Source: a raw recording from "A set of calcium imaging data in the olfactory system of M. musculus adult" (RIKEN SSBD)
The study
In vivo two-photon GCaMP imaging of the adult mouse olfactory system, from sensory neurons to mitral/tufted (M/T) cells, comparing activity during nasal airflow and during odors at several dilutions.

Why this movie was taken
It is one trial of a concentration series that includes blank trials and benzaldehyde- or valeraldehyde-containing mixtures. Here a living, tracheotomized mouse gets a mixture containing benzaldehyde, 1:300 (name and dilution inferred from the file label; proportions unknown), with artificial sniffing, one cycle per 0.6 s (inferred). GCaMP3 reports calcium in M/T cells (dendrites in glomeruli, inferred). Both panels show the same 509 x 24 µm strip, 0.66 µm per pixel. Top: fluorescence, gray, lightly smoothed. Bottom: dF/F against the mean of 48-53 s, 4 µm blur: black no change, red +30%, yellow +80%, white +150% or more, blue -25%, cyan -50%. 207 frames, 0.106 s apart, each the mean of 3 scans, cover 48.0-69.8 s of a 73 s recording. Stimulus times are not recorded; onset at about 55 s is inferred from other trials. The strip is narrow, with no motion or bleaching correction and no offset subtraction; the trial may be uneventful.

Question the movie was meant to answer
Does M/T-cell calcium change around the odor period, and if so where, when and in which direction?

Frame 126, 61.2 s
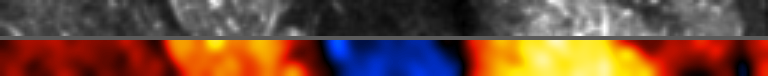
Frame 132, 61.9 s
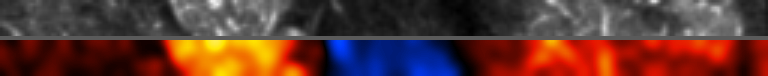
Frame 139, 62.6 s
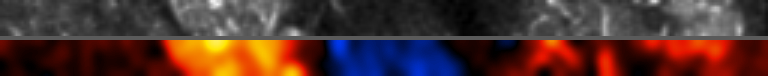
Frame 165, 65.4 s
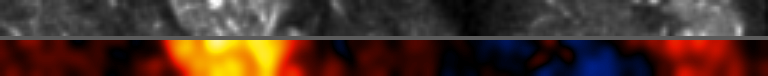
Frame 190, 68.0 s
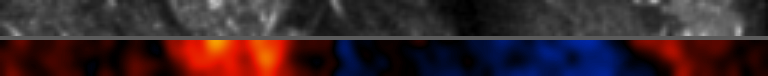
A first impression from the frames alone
Three neighbouring glomeruli shift upward together as the strongest one collapses. Seen: while the tuft just beyond the gap falls between 61.7 and 62.6 s, the leading tuft climbs above its preceding peaks, the intervening tuft's suppression lifts and the far-end patch brightens over most of its area. These three start from different states (adapting excitation, suppression, mild excitation) and lie on both sides of the falling tuft, yet move in the same direction within about 1 s. The notes record that raised signals fall at this time in a no-odor trial, so a valve change alone would predict the opposite. Inference: the strong glomerulus, or the odor recruiting it, may impose a shared divisive inhibition (short-axon cells or granule cells) that is released when its drive ends. Falling concentration relieving receptor adaptation could do the same.

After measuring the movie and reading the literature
Two patches rebound without their strong neighbour's collapse
When an odor ended, three patches of mouse olfactory-bulb tissue brightened as their strongest neighbour went quiet, but in the one trial where that neighbour had not responded, two of the three brightened anyway, so its collapse is not required for those two; the actual cause is untested.

What cannot be tested comes first: the strong glomerulus was never manipulated, odor concentration in the nose was not recorded, and there is one trial per condition in one mouse. The cause of the rise is therefore inference.

The rise itself is seen. Each patch is presumably the dendritic tuft field of one glomerulus. In the 1:300 trial the strong glomerulus starts falling at 61.12 s; the intervening and leading tufts begin rising at 61.76 and 61.86 s, about one 0.6-s sniff later, while the far-end ramps without a clear onset. From 60.7 to 62.6 s the strong glomerulus changes by -1.62 dF/F and the leading, intervening and far-end tufts by +0.54, +0.19 and +0.14, beyond equal-length changes in baseline and odor periods: 3 of 3 tufts, one event. Drift, saturation and repeated frames do not explain it. The movie is averaged over three scans, smoothed and gamma-mapped, from a 24-µm strip. The rises survive a different offset or no gamma inversion and appear in the color panel, and three-scan averaging cannot create second-long changes (inference). The strip cannot show other active glomeruli.

Release by the strong glomerulus alone fares poorly. In 1 of 1 odor trial where it does not respond (1:2700), intervening and far-end still rise, to +0.51 and +0.29. In 1 of 3 trials where it collapses (1:100), intervening stays near -0.5. At 1:900 the smallest collapse goes with their largest rises. Against my reading, the leading tuft rebounds strongly in the 2 of 2 large-collapse trials, and at 1:2700 the leading tuft itself collapses about 0.7 s before the other two rise, so release by another active glomerulus stays open. The joint rise of three recurs in 0 of 4 other movies.

I first thought dose set the timing. Intervening peaks at 63.9, 64.5 and 68.7 s at 1:2700, 1:900 and 1:300, and not at all at 1:100. But half-rise ties at 62.5 s for the two lowest doses, detected onset runs in the opposite order, leading peaks tie at 1:900 and 1:300, and the far-end is unordered. What remains is that each tuft's post-odor change differs between odor trials. Falling concentration or bulb OFF responses could do this; they are not separable here. The blank shows no rise, though it is brighter and itself responds at 55 s.

The nearest opened paper reports OFF responses anticorrelated with ON in mouse M/T glomeruli and lists mixtures and concentration as untested. This is a small new case of that kind. The source paper was not found and may plot these trials.

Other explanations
R1. Shared inhibition released by the strong glomerulus alone: about 10%. For: its fall leads two of the rises by 0.6-0.7 s in trial 36; leading rebounds strongly in the 2 of 2 large-collapse trials. Against: points 1-3 above. A private effect on the leading tuft is not excluded, and is confounded with dose.
R2. Bulb OFF response or inhibition released by whichever glomeruli were active, seen or unseen: about 35% (part of the committed account). For: 1:2700, where the leading tuft collapses first; PMC13066794 proposes this. Against: intervening fails to rise at 1:100 in 1 of 1; PMC8059884's abstract says suppressive M/T calcium signals were nearly always matched by glutamate suppression.
R3. Falling concentration relieving receptor-neuron overload or adaptation (the first reader's second option): about 35% (rest of the committed account). For: fuller recovery comes later at higher nominal dose in intervening. Against: onset order opposite, far-end unordered, no concentration record.
R4. Valve or airflow change alone: about 5%. In 1 of 1 blank, intervening falls (-0.41) and leading and far-end stay nearly flat (-0.02, -0.07). The blank is brighter and itself responds at 55 s, so it is an imperfect control.
R5. Motion, bleaching, scattered light, display processing: about 3%. Scatter from the falling tuft would lower neighbours (inference).
Other or combined causes: about 12%.

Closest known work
Nearest opened: PMC13066794 (passages). Same: two-photon imaging of mouse M/T glomerular dendrites; OFF responses anticorrelated with ON; it discusses rebound excitation of glomeruli suppressed during odor and release of odor-evoked inhibition. Differs: monomolecular odors at fixed concentration; it says mixtures and concentration ranges remain to be tested. Left as new here: only that, in one mouse with one trial per label, the sign and size of the post-odor change in a given tuft differ between dilutions.
PMC3578271 (passages): OFF and INHIBITED responses in juxtaglomerular neurons; different cell class.
PMC6397952 (passages): M/T cells responding to concentration decrements; total spike count per sniff, not glomerular calcium.
PMC8059884 (passages): diverse glutamate input dynamics; M/T suppression mostly matched by glutamate suppression.
PMC11908152 (passages): monotonic and non-monotonic M/T glomerular concentration responses with a normalization model; passages seen do not treat offset.
PMC6367436 (abstract only): strong lateral inhibition scarce, from a handful of unorganized surrounding glomeruli.

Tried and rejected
My first draft claimed that dose sets the delay of the rebounds. The added check and the onset table do not support it: peak and half-rise order only partly agree, detected onset runs the opposite way, and the far-end is unordered. Claim withdrawn.
Opening a fifth movie failed: not in the list. Registration: up to 1.5 px drift in the 1:100 trial, mainly late, small for ROIs 60-120 px wide. The 4-SD detector missed the far-end onset in trial 36 although the sniff-averaged rise is clear. At 1:2700 the unresponsive strong ROI also rises +0.13 (detected from 61.86 s), and +0.06 in the blank, a return from mild suppression. In the fixed 60.7-62.6 s window the 1:2700 intervening and far-end changes are only +0.03 and +0.06, because intervening dips first (to -0.19) and far-end sinks to +0.04; the rises come later. The thin gap ROI (x 458-472) was dim and beside the strong tuft, so not used.

